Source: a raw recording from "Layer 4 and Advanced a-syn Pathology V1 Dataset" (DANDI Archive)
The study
The authors inject alpha-synuclein preformed fibrils, which seed Lewy-like aggregates, into mouse primary visual cortex (V1) and image neuronal calcium there in living mice, in layer 4 at 3-6 months after injection and, in another mouse line, at an advanced stage.

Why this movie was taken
It is one of many runs collected to follow neuronal activity over months; nobody chose it for what it shows, and it may be uneventful. It is a spontaneous activity run in Scnn1a-Cre:GCaMP8s mouse 1302, 6 months after injection; the file does not say whether this mouse got fibrils or was a control. Two-photon imaging of GCaMP8s, a calcium indicator mainly in layer 4 excitatory neurons, brighter when they fire; it does not label aggregates. Left: fluorescence, fixed contrast. Right: rise above baseline (dF/F against each pixel's 30th percentile in this clip), black 0% to white +69%, dim pixels damped; fine speckle is noise, embossed edges are tissue motion. The clip is 59.6 s cut from a longer run (raw frames 1980-2579 of 3000, 10 Hz), 150 frames, 4 raw frames averaged into each (0.4 s). Rigidly aligned (largest shift 1 px), smoothed; bleaching not corrected. Scale not recorded; the picture may be rotated or mirrored.

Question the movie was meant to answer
Which cells, if any, change in calcium signal without a recorded stimulus, when, where, and are any changes shared between cells?

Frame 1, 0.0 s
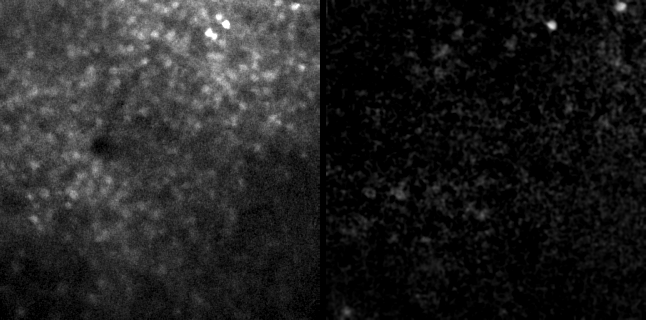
This is layer 4 of mouse visual cortex, a dense sheet of small excitatory neurons that normally receive thalamic visual input and excite one another and the layers above. Spikes open voltage-gated calcium channels, and GCaMP8s reports the calcium entering the soma, brightening quickly and fading more slowly as calcium is pumped out. Without a recorded stimulus, activity would come from ongoing thalamic and recurrent drive, shaped by arousal. The run asks which neurons fire this way and whether they do so together; fibril-seeded aggregates could alter that balance, but this mouse's treatment is unknown and aggregates are unlabelled.

The population is mostly near baseline, with a few neurons active. Two somata stand out in dF/F, one in the bright cluster near the field's edge and one close to the adjacent corner, so both have probably fired recently. Neighbours in that cluster are equally bright yet show little rise, which suggests steady high calcium or strong indicator expression rather than a new event. Two weaker somata across the field, one ring-shaped as expected when the indicator is kept out of the nucleus, are slightly raised. The dark spot with its faint trailing streak is probably a blood vessel, which contains no indicator.

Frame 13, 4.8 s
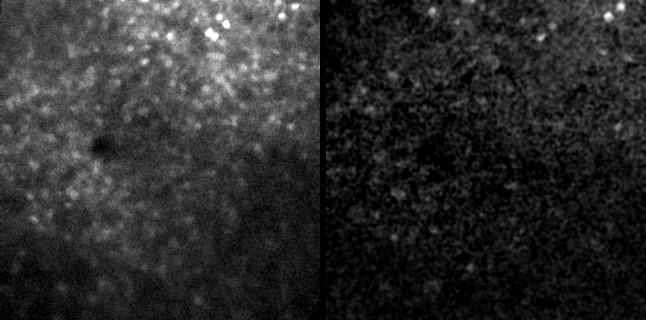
Layer 4 keeps its activity in scattered single neurons that take turns. The active soma in the bright cluster holds until about 2.4 s and then fades over roughly two seconds, consistent with calcium being cleared after its firing stopped. The corner neuron stays high throughout, longer than one brief transient should last, so it has probably kept firing. A soma at the nearby field edge is raised from about 1.6 s and then weakens, and a loose group on the opposite side rises faintly around 2.4-4.0 s. By 4.8 s a neuron beside the corner cell has switched on, and another beside the bright cluster has strengthened.

From 4.0 s a diffuse dF/F haze also spreads between somata. The whole field brightens by about 4-7%, dim tissue included, and silent structures gain contrast along with it, which neuropil calcium alone should not cause. Most of the haze is therefore probably a field-wide brightness change. The brighter half rises slightly more, so some neuropil calcium from common drive remains possible there. Most somata show no distinct transient, so there is little sign of shared firing.

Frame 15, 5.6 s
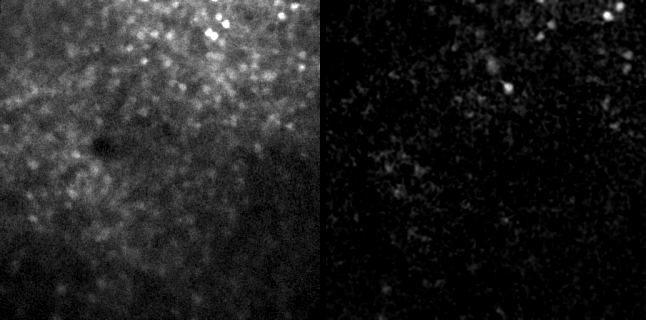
Individual neurons keep firing as the field-wide brightening ends. The diffuse dF/F between somata thins at 5.2 s and is almost gone by 5.6 s, a fall of about 7-8% in bright and dim tissue alike. So quick and even a loss fits a brightness change better than calcium being cleared from neuropil, so it gives no good evidence that a common input has stopped.

Against this quieter background, a neuron beyond the bright cluster switches on, faint at 5.2 s and strong at 5.6 s. Its stub-like extension is probably a proximal dendrite filling with calcium. A blurrier patch beside it rises over the same frames, perhaps an out-of-focus cell sharing its input.

Two neighbours at the near edge also become raised, and two somata by the bright cluster stay active. One of the corner pair dips at 5.2 s and returns, which fits renewed spiking or slight movement. Any sharing is confined to a few cells; most somata show no transient.

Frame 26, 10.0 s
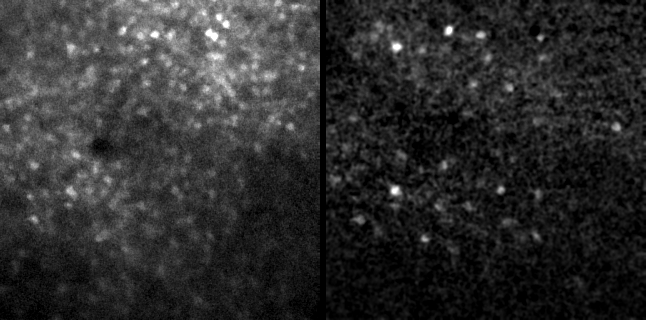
Layer 4 hands activity from one set of neurons to another, and a few of the new cells start together. The corner pair sinks close to baseline by about 8.8 s, as calcium clears after their long bout. The neuron beyond the bright cluster dims by 6.4 s but stays weakly raised, perhaps from occasional further spikes.

From 7.2-8.0 s, new somata rise on the opposite side of the bright cluster and around the vessel, some of them building over one to two seconds as spikes accumulate. At 8.8 s, however, a soma near the cluster and two somata in the mid-field leave baseline within the same 0.4 s frame, and another beyond the vessel jumps with them. That suggests a brief common input to a handful of cells, although so few coincident onsets could also arise by chance.

At 9.2 s diffuse signal is patchy around the active groups, up about 6% on the vessel's side with almost no change around the bright cluster, which fits local neuropil activity. By 10.0 s the whole field has brightened, dim tissue included; that later part is probably a brightness change rather than a shared rise in calcium.

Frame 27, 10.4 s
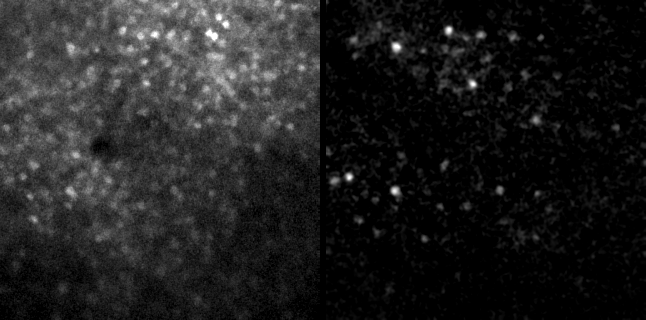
Layer 4 keeps a patchwork of active neurons as the diffuse signal collapses. The haze at 10.0 s is largely gone within one 0.4 s frame, falling about 8-10% in bright and dim tissue alike while silent structures lose contrast in step. So even a change fits a field-wide brightness shift better than calcium being cleared from neuropil.

Individual neurons still start firing. A soma between the bright cluster and the vessel goes from faint to strong, and another near the field edge beyond the vessel switches on beside a weaker neighbour. A third, on the dim side of the bright cluster, strengthens. Such jumps within a frame suggest short spike bursts, and because they occur as the field darkens, a brightness change cannot produce them. Three strong somata stay high, probably still firing, while one at the opposite edge fades as calcium clears.

Faint signal lingers among the active cells on the bright side, perhaps local neuropil. Co-activity is sparse and scattered, with no population-wide volley.

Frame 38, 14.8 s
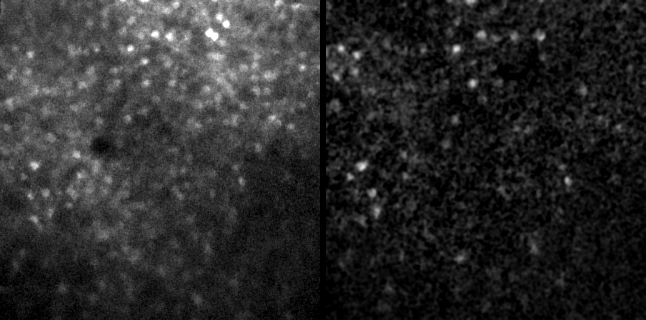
Layer 4 keeps passing activity between small sets of neurons, with no population volley. Two somata strong at 10.4 s, one at the field edge and one beyond the vessel, fade to near baseline over about two to three seconds, consistent with calcium clearance after firing stopped. The neuron between the bright cluster and the vessel stays raised throughout, so it has probably fired repeatedly.

New cells join gradually: a soma near the bright cluster is faint at 12.0 s and strong by 14.0 s. Several beyond the vessel and a trio near the edge on the vessel's side also strengthen by 14.0 s, and one of the trio is already weaker at 14.8 s. One soma beyond the vessel brightens while its neighbour dims, so adjacency alone does not synchronise them. Similar onsets in the two groups could reflect shared drive, but their different decays suggest individual spiking.

The whole field drops to about 12% below its usual level at 10.8 s, dim tissue included, and recovers by 12.0 s. A dip below baseline everywhere is brightness change, not neuropil falling silent.

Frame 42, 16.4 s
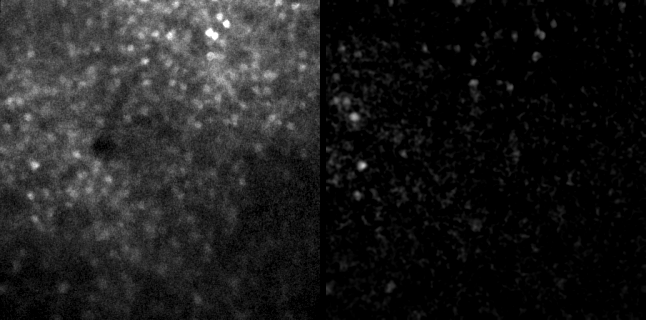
Layer 4 is letting one loosely co-active set lapse while a few neurons keep firing or switch on. Beyond the vessel, one soma stays strong throughout, outlasting a single brief transient and so probably still spiking, while its neighbours fade by 16.0 s. The trio near the edge on the vessel's side weakens from about 15.6 s. Between the bright cluster and the vessel, one soma fades early and another holds until 16.0 s, then drops. These staggered declines fit each cell clearing calcium after its own last spikes.

Between the trio and the persistent cell, a new neuron rises faintly at 16.0 s and strongly by 16.4 s, with two weaker neighbours, perhaps sharing local input. A soma just below the bright cluster also switches on at 16.4 s, clear in raw fluorescence too, consistent with a spike burst.

The diffuse signal falls across the field, dim tissue included, probably a focus or brightness drift that exaggerates the fading.

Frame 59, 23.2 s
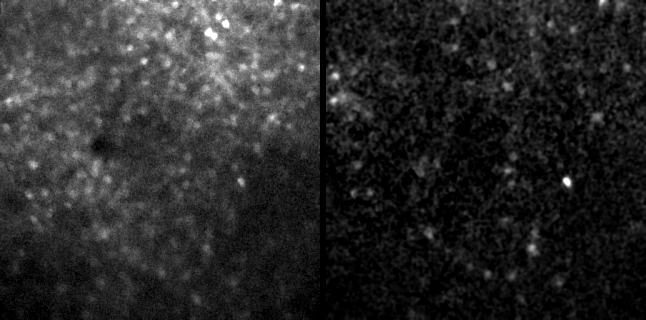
Layer 4 continues to hand activity from neuron to neuron, with no population volley. The soma just below the bright cluster is already fading at 16.8 s and back to baseline by about 17.2 s, so its firing was very brief. The long-active cell beyond the vessel weakens by 17.6 s but stays faintly raised, perhaps from occasional spikes, while the newer neuron near it fades more completely by 20.0 s.

A soma beside the vessel rises at 16.8 s, peaks near 17.2 s and is mostly down by 18.8 s. By then a neuron between the vessel and the bright cluster is strong; it holds through 20.8 s, so probably kept firing, then clears by 23.2 s. Two neighbours at the field edge beyond the vessel switch on in turn, by 20.8 and 22.0 s, and overlap, perhaps through shared local input. Signal around the second at 23.2 s could be neuropil.

At the dim tissue's border, a neuron stays weakly raised from about 20.0 to 22.0 s and then jumps to intense at 22.4 s, holding through 23.2 s; sparse spikes have probably given way to a burst. The haze flickers even in dim tissue, which argues against shared activity.

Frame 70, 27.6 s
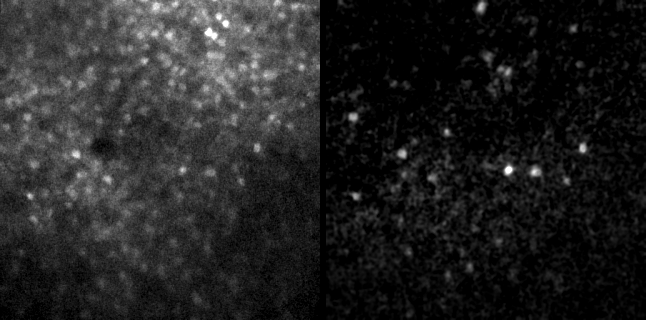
Layer 4 replaces one active set with another, now with clearer local co-activity. The neuron at the dim tissue's border stays intense until about 26.0 s, probably still spiking, and then declines by about half over the next two seconds as calcium clears. A second neuron farther along that border switches on at 25.2 s, weakens by 27.2 s and rises again at 27.6 s, so the border holds two separately firing cells. A neuron between the vessel and the bright cluster switches on by 24.0 s, peaks near 24.4 s and has fallen by about half at 27.6 s; the weaker tail beside it is probably a proximal dendrite or an out-of-focus neighbour.

Beyond the vessel, three close neighbours strengthen together by 24.8 s, then weaken unevenly until mainly one remains. Shared local input could start them together while each cell's own spiking sets its decay.

In the mid-field, a soma faint at 24.0 s is strong by 25.6 s and stays so, probably through repeated firing; its neighbour joins only at 27.6 s. By 26.8 s two adjacent cells beside the vessel and another farther out have switched on, the smaller of the pair fading first.

At 27.6 s the weak haze occupies only half the field and is too slight to tell neuropil activity from a brightness change.

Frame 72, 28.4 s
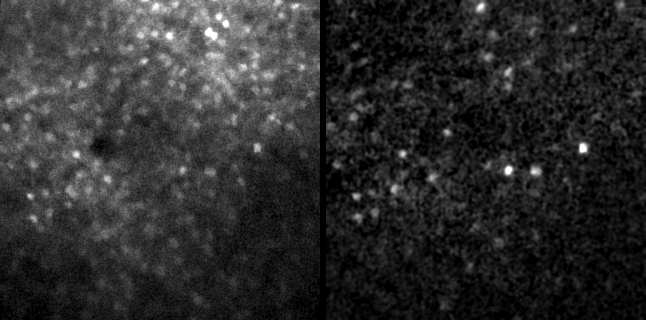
Layer 4 keeps a few neurons firing while others renew or begin their activity, still without a population volley. The second neuron at the dim tissue's border, active on and off since 25.2 s, climbs to intense by 28.4 s and brightens in raw fluorescence too, which suggests a fresh spike burst before its calcium had fully cleared. It is not the border cell that burst at 22.4 s: that one lies several soma widths away and has sunk close to baseline by now. The strong mid-field soma and its neighbour hold steady, outlasting a brief transient, so both are probably still spiking.

Beyond the vessel, a small group strengthens over these 0.8 s: two neighbours are faint at 28.0 s and distinct by 28.4 s, joined by another soma nearer the vessel, beside a cell already active. Shared local input could explain this, though the field brightens at the same time and adds to it. A soma nearer that field edge weakens meanwhile, so the recruitment is selective.

The haze spreads from half the field to nearly all of it, dim tissue included, more like a brightness change than neuropil activity.

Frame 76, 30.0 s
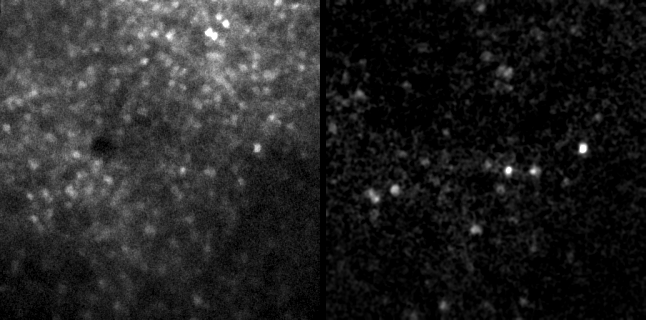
Layer 4 narrows to a few persistently active neurons as the loose group beyond the vessel breaks up. The neuron at the dim tissue's border and the mid-field pair stay raised through 30.0 s, so they are probably still spiking. The mid-field pair's long overlap could reflect shared drive, but the two began at different times.

Beyond the vessel, the soma nearest it fades over about a second, and the cells toward the field edge also fall back, as expected when calcium clears after firing stops. One member instead stays strong, and a new neighbour between it and the edge switches on at 30.0 s, so the group is not switching off as a unit. Below the mid-field pair, one soma rises briefly around 28.8-29.2 s and then weakens, while another farther out appears by 29.2 s and persists.

The haze falls steadily across the field, dim tissue included, so focus or brightness drift probably exaggerates the weaker declines.

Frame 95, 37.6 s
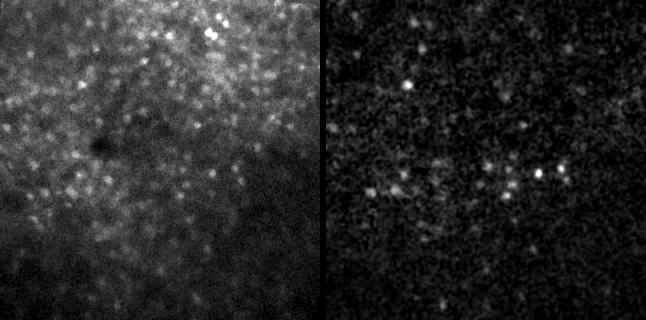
Layer 4 ends one long bout and then recruits a compact mid-field group. The neuron at the dim tissue's border stays strong through 32.4 s, drops to roughly 60% of its peak by 33.2-33.6 s and keeps fading, and the mid-field pair weakens too. Because these cells dim even as the whole field recovers its brightness after a dip at 32.4-32.8 s, the decline probably reflects calcium clearance after spiking stopped.

By 33.6 s three somata near the corner on the vessel's side of the bright cluster are strong or raised, and they decay unevenly. Below that cluster, another soma builds from 35.2 s, peaks near 36.4 s and weakens.

Between 35.2 and 36.4 s several mid-field neurons switch on, the brightest at or beside the old pair's second member. This is one of the clearer local co-activations so far, perhaps through shared thalamic or recurrent input. Some fade by 37.6 s while others persist, so individual spiking still differs. A neuron between vessel and corner builds to a strong signal, and a few cells beyond the vessel rise again, without a population volley.

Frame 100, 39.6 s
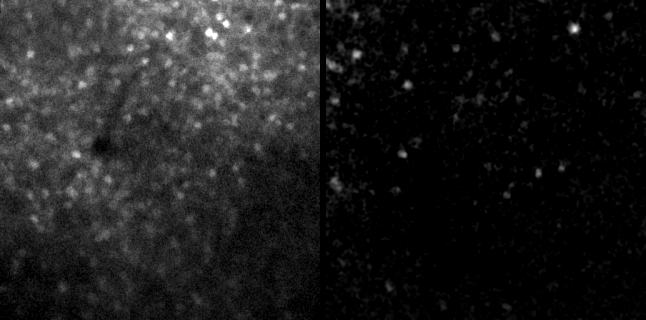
Layer 4 lets the compact mid-field group lapse while a few scattered neurons take over. Most of its members fade unevenly by 39.2 s; the brightest stays strong until about 38.4 s and is only weakly raised by 39.6 s. Their shared onset followed by different decays fits common drive ending while each cell clears calcium after its own last spikes. The neuron between the vessel and the corner outlasts several of them, then weakens from 38.8 s, and the small set beyond the vessel falls back too.

Beside the bright cluster, on the side away from the vessel, a soma builds from faint at 38.0 s to strong by 38.8 s and stays high, brightening in raw fluorescence too, so it has probably fired a burst. A neuron near the corner strengthens by 39.2 s, and one beside the vessel rises around then. These onsets are far apart and staggered, with little sign of synchrony.

The field-wide drop at 39.6 s, dim tissue included, probably reflects focus or brightness drift and exaggerates the last declines.

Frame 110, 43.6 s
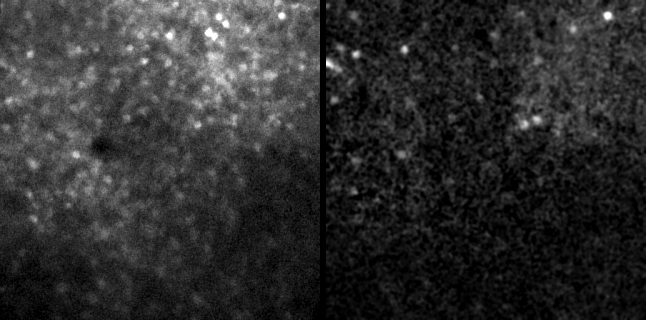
Layer 4 ends one sustained bout near the bright cluster as a close pair of neurons switches on there. The soma beside the cluster, on the side away from the vessel, stays raised through 42.8 s, probably by repeated firing, and is weak by 43.6 s. A neuron nearer the adjacent corner switches on at 42.8 s and intensifies, in raw fluorescence too, consistent with a burst. At the opposite edge, an elongated signal changes shape: its inner end peaks near 40.4-40.8 s and fades by about 42.0 s, while its outer end rises only at 42.4 s. These are probably two touching neurons firing in turn rather than one cell firing twice.

Two adjacent somata between the cluster and dim tissue are at baseline at 43.2 s and both clearly raised at 43.6 s. So close an onset suggests shared local input. The surrounding haze reaches about 13% on this side against about 4-6% elsewhere, so regional neuropil activity may ride on a field-wide brightening. Because it fills only this frame, however, uneven brightness or motion remains a serious alternative. There is still no population volley.

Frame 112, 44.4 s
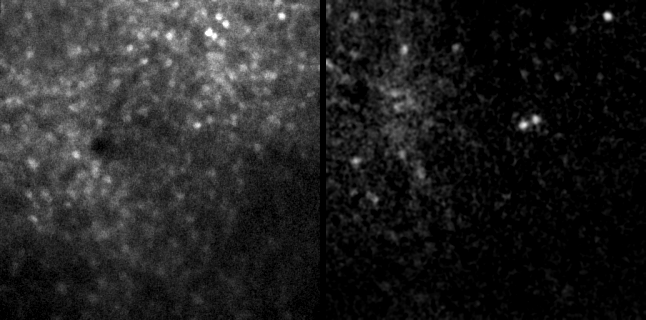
The close pair between the bright cluster and dim tissue keeps its calcium high together, so both neurons have probably continued to fire. They sharpen and intensify by 44.0 s, the one nearer the vessel slightly more, and hold through 44.4 s as the haze around them vanishes. Their rise is therefore cellular, and its shared timing still fits common local input. The neuron nearer the corner also stays strong.

The diffuse signal is lost from the bright-cluster side by 44.0 s, after a single frame, so that rise may have been only a brightness change. At 44.4 s a different patch appears around and beyond the vessel, up about 8% while dim tissue and the bright-cluster side sit below baseline, and one or two somata inside it begin to rise. A rise confined to one patch around newly active cells fits local neuropil activity better than a field-wide brightness change.

At the opposite edge, the elongated signal and a nearby soma fade, as expected from calcium clearance. A few cells beyond and beside the vessel become more distinct, probably the first to fire within this patch.

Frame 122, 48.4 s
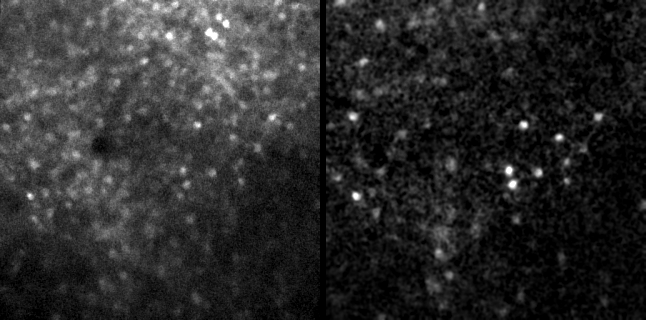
Layer 4 produces one of its clearest local co-activations, then shifts activity toward the dim tissue. By 44.8 s about six neighbouring somata beside the vessel are raised together, at least two of them jumping within one 0.4 s frame, and the neuropil around them peaks at about 13% while the rest of the field stays near or below baseline. Most hold to about 45.6-46.0 s and then decline; some are near baseline by 47.2 s, but the two strongest are still at roughly half their peak. Their shared onset fits a brief common input, thalamic or recurrent, followed by calcium clearance at rates set by each cell's own last spikes.

The close pair now diverges: both weaken by 45.2 s, but only the member nearer the vessel is strong again by 47.2 s, suggesting renewed spiking its partner did not share. Along the dim tissue's border, other neurons join in sequence: one peaks near 45.6 s, another is strong by 47.2 s, and two adjacent somata intensify together around 48.0-48.4 s, one of them the mid-field cell that fired for several seconds from 25.6 s. This looks like loosely shared regional drive rather than one volley. The neuron nearer the corner fades, while two cells far beyond the vessel become strong by 48.4 s.

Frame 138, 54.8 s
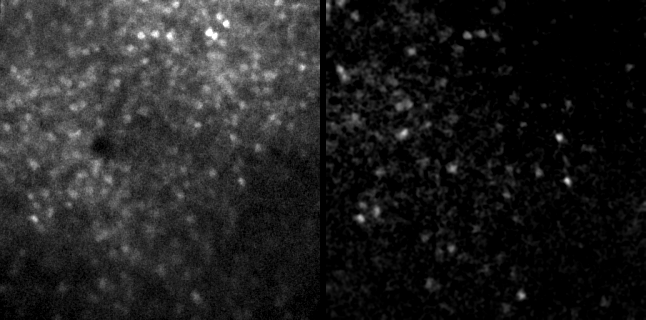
Layer 4 lets the co-active pair at the dim tissue's border fall silent while small local sets take over elsewhere. The two adjacent somata weaken in parallel from about 50.4 s and are near baseline by 53.6 s, as expected when shared drive ends and calcium clears. Farther along that border, one neuron turns strong at 53.6 s and another, already active near 47-48 s, peaks again at 54.0 s; both are weakening by 54.8 s. Their near-coincident bouts suggest briefly shared drive, and the first pair's silence is not regional.

Far beyond the vessel, activity passes between neighbours: one soma fades as a tight group rises at 50.4 s, then one member becomes intense at 51.6 s and declines slowly. Around the vessel, several neurons rise together by 52.8 s but separate afterwards, one staying strong at 54.8 s, which suggests brief common input followed by individual spiking.

Three somata in a row beside the bright cluster also rise, but the dark patches next to them suggest slight movement contributes.

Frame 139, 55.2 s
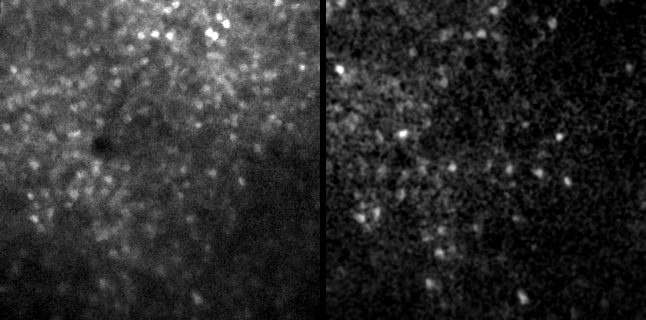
Layer 4 concentrates its strongest signals in two separate neurons while some of their neighbours fall silent. At the field edge on the vessel's side, a soma that has been active since about 51 s and had partly faded intensifies again within 0.4 s, sharpening in raw fluorescence too, consistent with a renewed spike burst. The signal touching it stays weak and diffuse, so it is probably a different cell or a process. The neuron beside the vessel that was already strong also intensifies, probably from further spiking, while two already faint somata between it and the bright cluster sink into the background. That split supports individual firing after their brief shared rise.

At the dim tissue's border, one of the two strong neurons weakens, the other barely changes, and a neighbour strengthens; the group far beyond the vessel dims. These declines occur although haze rises across the field, dim tissue included, so calcium clearance is likely. The haze itself again fits a brightness change, which makes the faint new somata uncertain. There is still no population volley.

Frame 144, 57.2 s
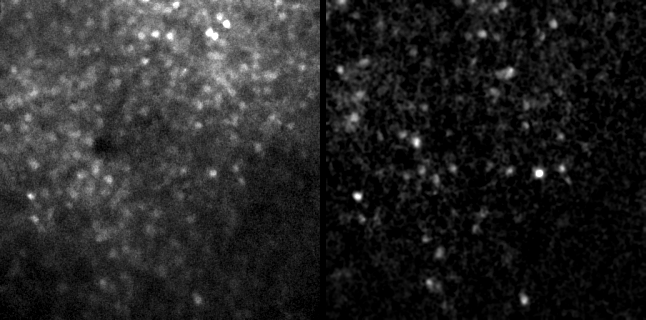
Layer 4 is turning over its active cells while one neuron at the dim tissue's border fires hard. That soma goes from moderate at 55.2 s to intense by 56.0 s and stays so, brightening in raw fluorescence too, so it has probably burst and kept spiking. A cell in line with it, toward the vessel, peaks at 55.6-56.0 s and then fades, so any shared drive was brief.

Far beyond the vessel, one soma switches on by 56.0 s and holds as two neighbours weaken. Beside the vessel, the strong neuron declines over about a second after 55.6 s, as calcium clears, and an adjacent cell fires only at 57.2 s, more a handover than co-activity. The field-edge neuron that burst at 55.2 s is clearly weaker by 57.2 s.

An elongated signal below the bright cluster builds from 56.4 s, perhaps two touching cells or a soma with its dendrite. Haze falls everywhere, probably a brightness change; it may exaggerate declines but cannot explain these rises.

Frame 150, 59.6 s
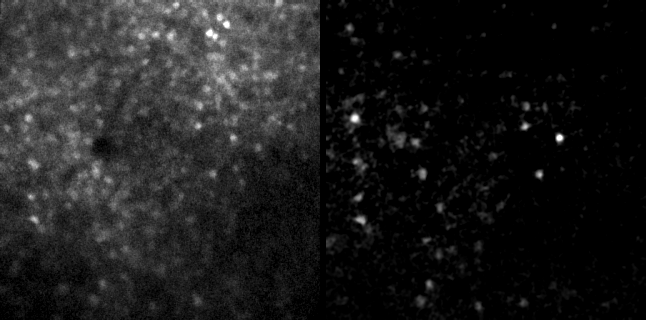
Layer 4 ends the clip still passing activity between individual neurons. The soma firing hard at the dim tissue's border holds until about 58.0 s and then declines to moderate, consistent with calcium clearing after its spiking slowed. A neuron nearby at the same border, already active near 47-48 and 54 s, goes from near background to intense between 58.4 and 58.8 s, in raw fluorescence too, which suggests another spike burst. Two somata between it and the bright cluster rise more weakly over the same second, perhaps from shared regional input, though slight tissue movement in these frames makes weak rises less certain.

Beside the vessel, one neuron fades after 57.6 s as a neighbour builds to 58.8 s, another handover. At the field edge beyond the vessel, a soma dims and then becomes intense at 59.6 s. The strong rises stand out as the haze collapses, so a field-wide brightness change cannot explain them; a faint patch by the vessel that outlasts it could be local neuropil.

Across the clip, sharing was brief and local, with no convincing population volley.

